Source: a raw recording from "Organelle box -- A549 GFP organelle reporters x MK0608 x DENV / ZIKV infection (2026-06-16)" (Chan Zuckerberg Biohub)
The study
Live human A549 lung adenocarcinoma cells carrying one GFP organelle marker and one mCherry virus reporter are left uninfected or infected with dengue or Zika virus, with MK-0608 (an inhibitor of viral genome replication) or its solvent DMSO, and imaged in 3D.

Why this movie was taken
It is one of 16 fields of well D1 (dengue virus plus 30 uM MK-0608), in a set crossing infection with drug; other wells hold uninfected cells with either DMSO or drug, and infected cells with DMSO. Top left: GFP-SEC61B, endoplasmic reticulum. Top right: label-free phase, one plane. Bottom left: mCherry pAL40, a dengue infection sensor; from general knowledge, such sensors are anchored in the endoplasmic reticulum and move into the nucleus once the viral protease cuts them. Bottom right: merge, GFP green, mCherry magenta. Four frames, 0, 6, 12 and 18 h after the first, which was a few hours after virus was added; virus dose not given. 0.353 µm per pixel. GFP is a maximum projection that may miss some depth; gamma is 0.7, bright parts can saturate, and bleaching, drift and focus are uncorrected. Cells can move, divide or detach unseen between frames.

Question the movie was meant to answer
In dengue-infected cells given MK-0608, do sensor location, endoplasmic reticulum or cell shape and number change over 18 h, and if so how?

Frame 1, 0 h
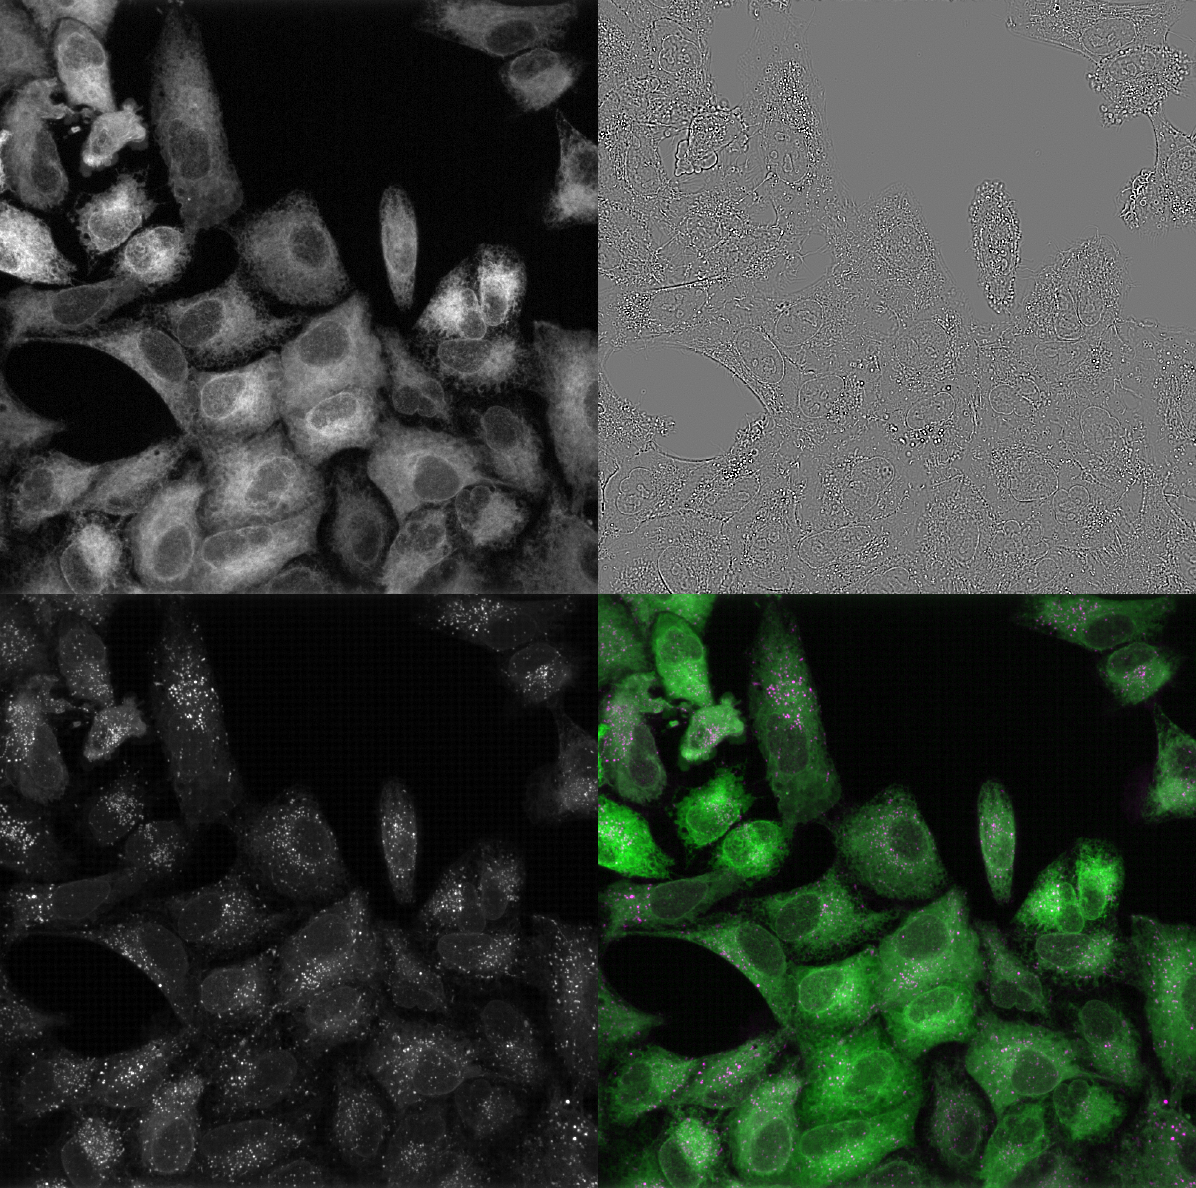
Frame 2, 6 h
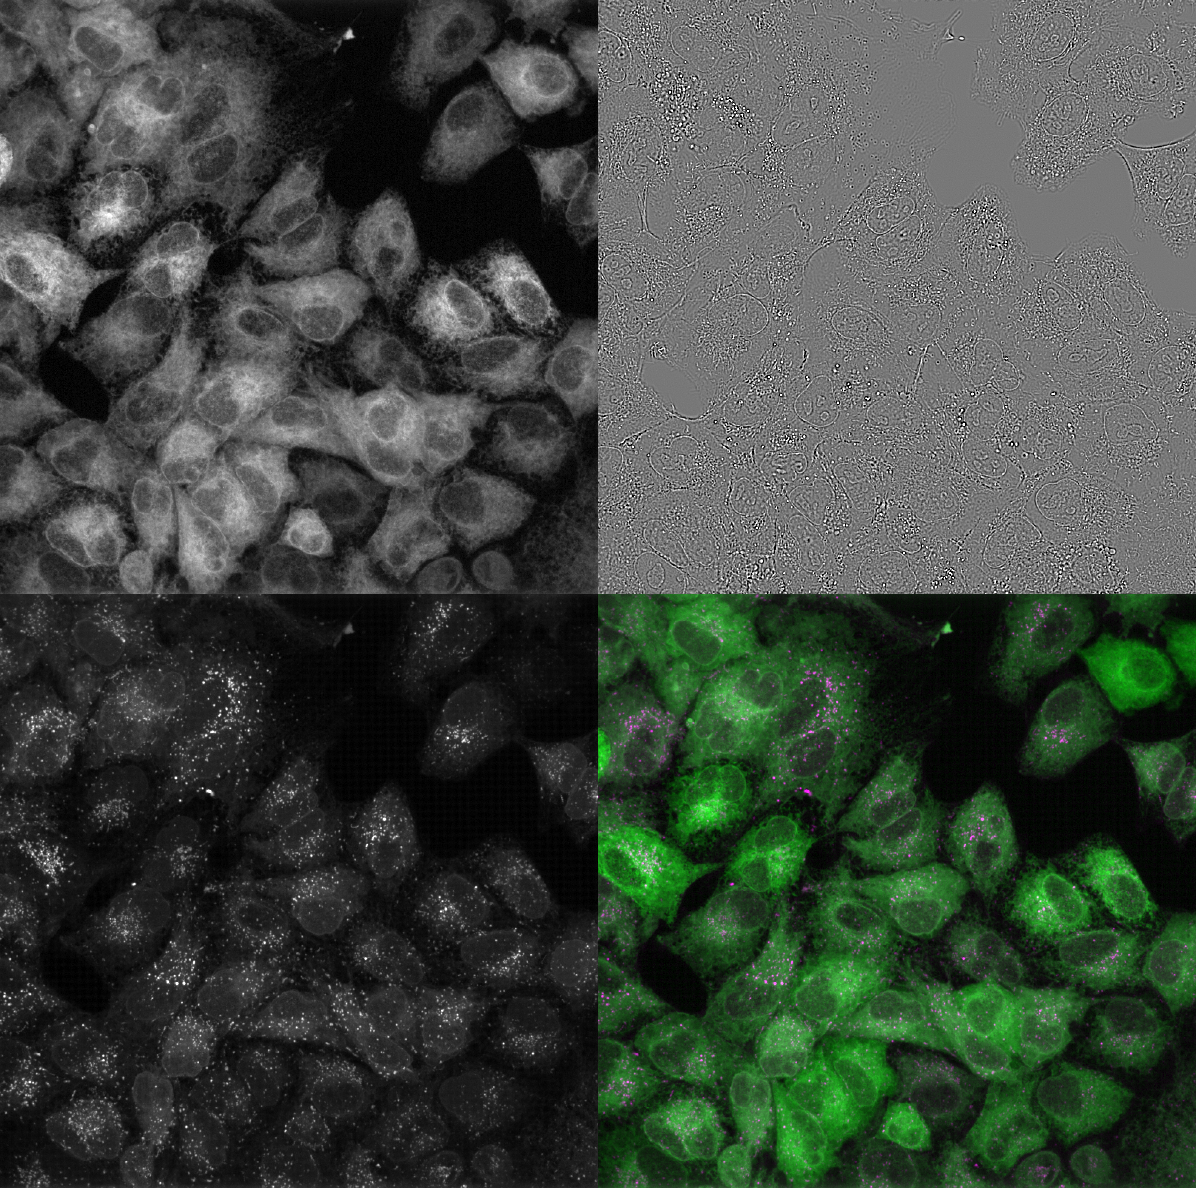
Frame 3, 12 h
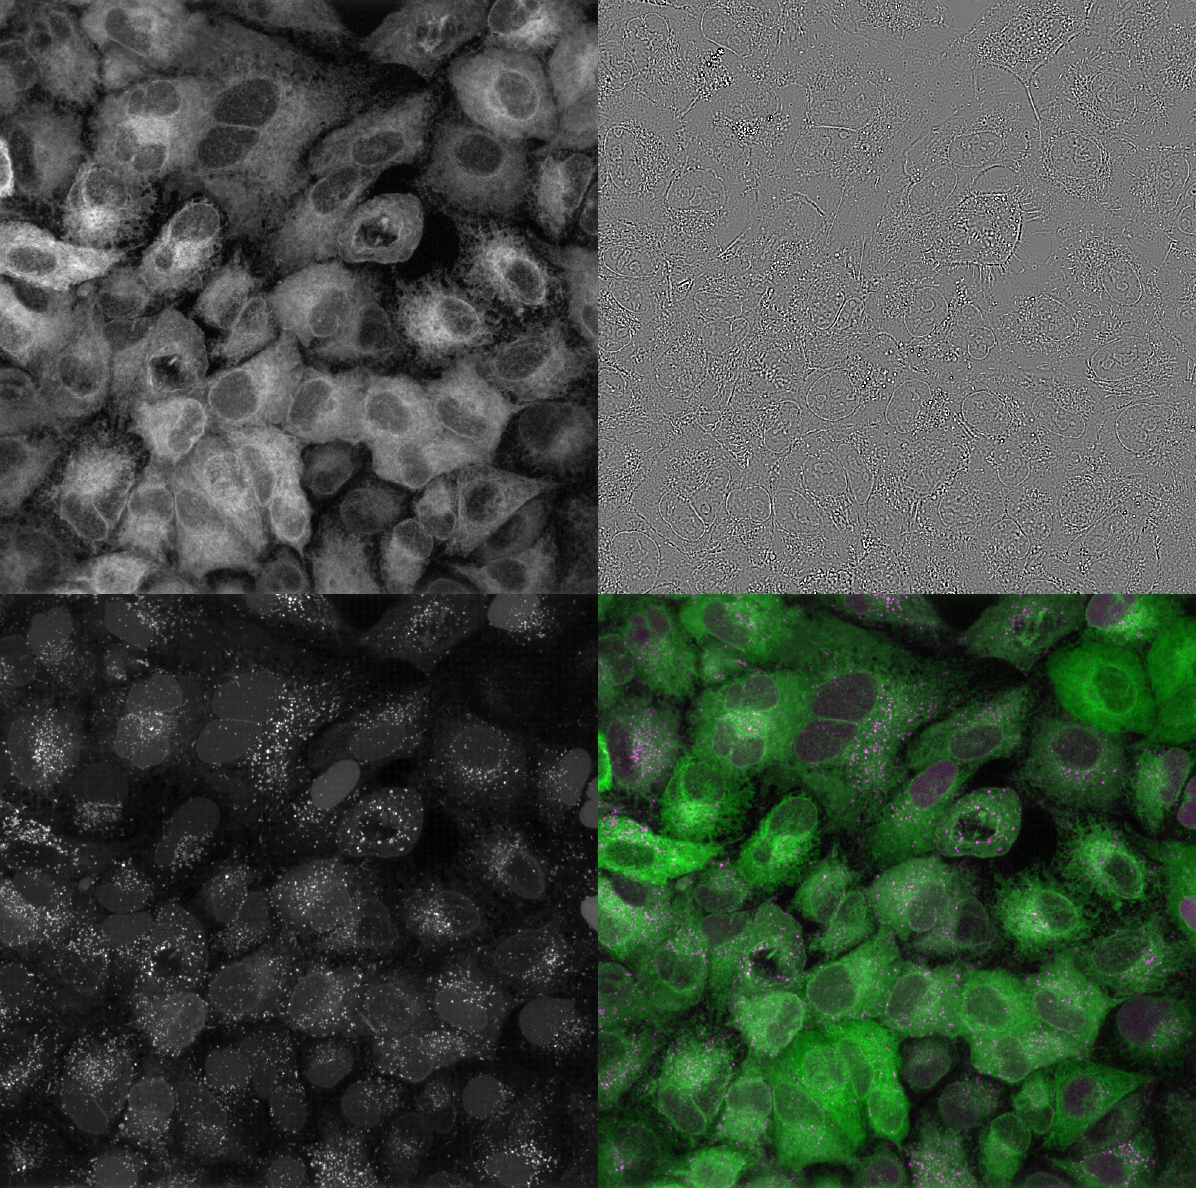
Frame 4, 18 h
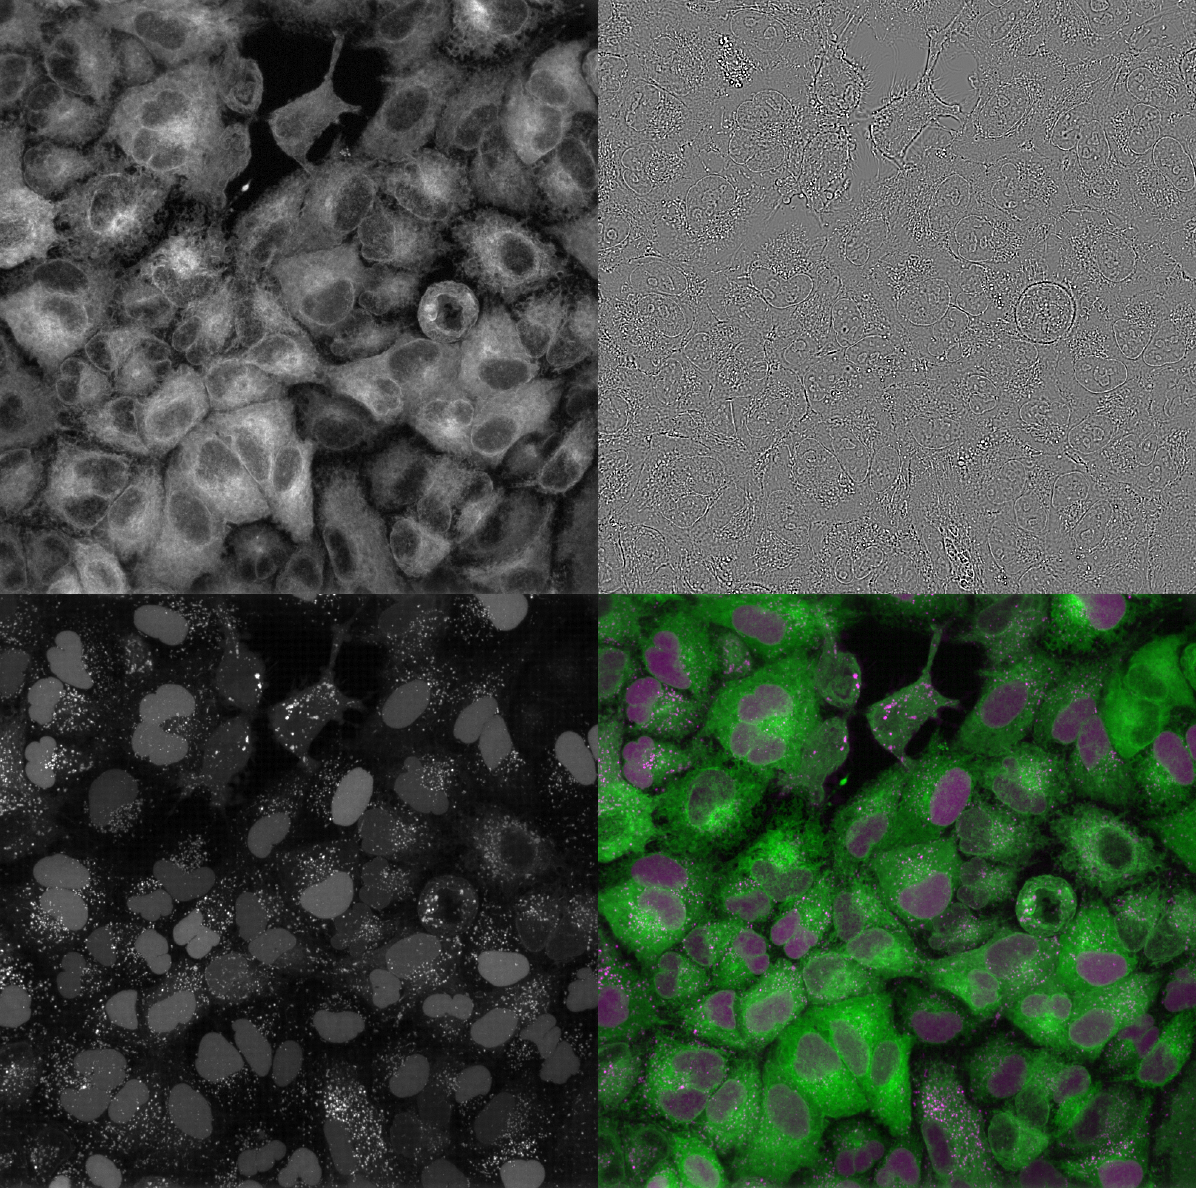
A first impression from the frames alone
Protease sensor reaches most nuclei under 30 uM MK-0608, late rather than never. Seen: no convincing nuclear mCherry at 0 or 6 h, weak fill in many nuclei at 12 h, and roughly four in five clearly filled at 18 h. Known from the set: uninfected fields with or without drug stay unfilled, and one infected DMSO field fills about 6 h earlier and ends nearly twice as bright. Inference: an inhibitor of genome copying delays and weakens protease build-up without preventing it. Either copying leaks through, or translation of incoming genomes alone crosses the sensor's threshold. The second would mean the sensor reports entry and translation as well as replication.

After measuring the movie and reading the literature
Dengue sensor still switches, late, under replication drug
In one well of dengue-infected lung cells given a drug against viral genome copying, a sensor of the viral protease still moves into many nuclei, but at least 6 hours later than in one well without drug, and the bright clumps of endoplasmic reticulum common in the untreated infected cells are almost absent up to 18 hours.

Dengue makes its proteins as one chain cut partly by its own protease. The mCherry sensor sits on the endoplasmic reticulum (ER) and should enter the nucleus once that protease cuts it. No movie here can say why it still does so under a drug against genome copying: RNA, NS3, a replication-dead genome and replicate wells are missing.

What is seen: in the main field nuclei are dark at 0 and 6 h, weakly filled at 12 h and clearly filled at 18 h, about 57 of 72 by eye. Two more fields of the same well are patchier. A conservative score calibrated on uninfected cells finds 11/144 drug nuclei switched at 12 h and 81/192 at 18 h, against 91/111 and 111/122 in the DMSO well and 0/140 in uninfected cells at 18 h. So 'most nuclei' holds by eye, not on the strict score. The lag exceeds 6 h; its 12 h upper limit rests on viewing, since the score is not specific at 6 h. The twofold brightness gap largely disappears among filled nuclei.

The likeliest cause, inferred, is leaky inhibition. The rise is late and steep, where protease from incoming genomes should act early. Against this, some nuclei brightened slightly before switching, and uninfected nuclear signal drifts upward too. A leak would be ordinary: reported EC50 values on related viruses are 5-15 uM (PMC4862633). Virus dose and drug timing are unrecorded, so a difference between the two wells remains possible.

The less expected feature is in the green channel. Many DMSO cells gather SEC61B-marked ER into bright clumps beside the nucleus; switched drug cells rarely do: 2/72 at 18 h, against 24/59 and 45/73 in DMSO at 12 and 18 h, and 6/117 uninfected. The decisive question is whether clumps merely lag. Only six drug nuclei stayed switched for both last frames; one had a clump, against 42 of 63 in DMSO. The gap fades in the dimmest nuclei, and DMSO cells not scored as switched often have clumps. The green channel is a maximum projection, so thicker or rounder DMSO cells could add to it; projection cannot explain nuclear fill absent from identically processed uninfected fields.

The nearest paper opened, PMC9640912, follows dengue with a similar sensor; perinuclear ER gathering is known (PMC10754076). I found neither combined with a polymerase inhibitor. The delay is a new case of a known kind; the ER difference needs replicate wells and longer films.

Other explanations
1. Translation of incoming genomes alone crosses the threshold (about 20%). For: a catalytic sensor accumulates product; slight early brightening. Against: no clear fill at 6 h, steep late rise. Needs a replication-dead genome; cannot be run here.
2. Drug added late or slowly activated in cells (about 10% as main cause; overlaps with a leak). For: timing is not in the record. Against: early copying should give early fill, which is not seen.
3. Well-to-well difference in virus dose or plating, not drug (about 10%). For: one well per arm. The shift in all three D fields against both C fields does not remove this, because the fields share wells.
4. Imaging artefact, projection, focus or bleaching (<2% for nuclear fill). Against: identical processing and fixed contrast give 0/140 in uninfected fields at 18 h; saturation negligible.
5. Non-viral or drug-induced sensor release (<2%). Against: uninfected+drug 0/51 at 18 h.
6. Cells with little sensor (green-only cells) cannot score, so percentages understate switching in every arm.

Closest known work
Nearest: PMC9640912 (opened, passages), FlavER, an ER-anchored NLS sensor cut by flavivirus protease. Same: dengue drives nuclear entry (from about 8 h after infection, MOI 10, U2OS), cleavage follows NS3 and virus dose, ER signal rises with translocation. Differs: the passages I read describe no polymerase inhibitor; other cells and ER marker. Left as new: this kind of sensor under a polymerase inhibitor, and switching with little ER clumping.
PMC4862633 (opened, passages): 7DMA (the same compound as MK-0608; established knowledge) on Zika in Vero. Same: dose-dependent, partial inhibition; acts at onset of RNA synthesis. Differs: Zika, fixed cells, RNA and antigen endpoints, no live protease readout.
PMC10754076 (opened, passages): flaviviruses gather host ER into perinuclear main replication compartments; bortezomib and a lipid-synthesis inhibitor disrupt them. Same: juxtanuclear ER. Differs: the passages returned show no polymerase inhibitor or protease sensor.
PMC11578589 (not opened, abstract): Zika replication organelle biogenesis; a lead only.
PMC5697845 (not opened, abstract): another dengue protease sensor with nuclear translocation.

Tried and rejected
GFP-only nucleus detection found 5-19 nuclei per frame and was dropped. A random-forest nucleus map was too blurred. A contrast score with a GFP filter undercounted obvious fills. The unrestricted ring ratio fired on unfilled nuclei; it was replaced by a cell-restricted ring calibrated on uninfected fields, which is conservative (28/66 against about 57/72 by eye in D_1_4). Restricting to GFP-positive cells with little background lowered the C clump counts a little but kept the contrast (a check vs 35). One view failed because the folder was not opened in this session. Secondary spread was not testable at 6 h spacing.

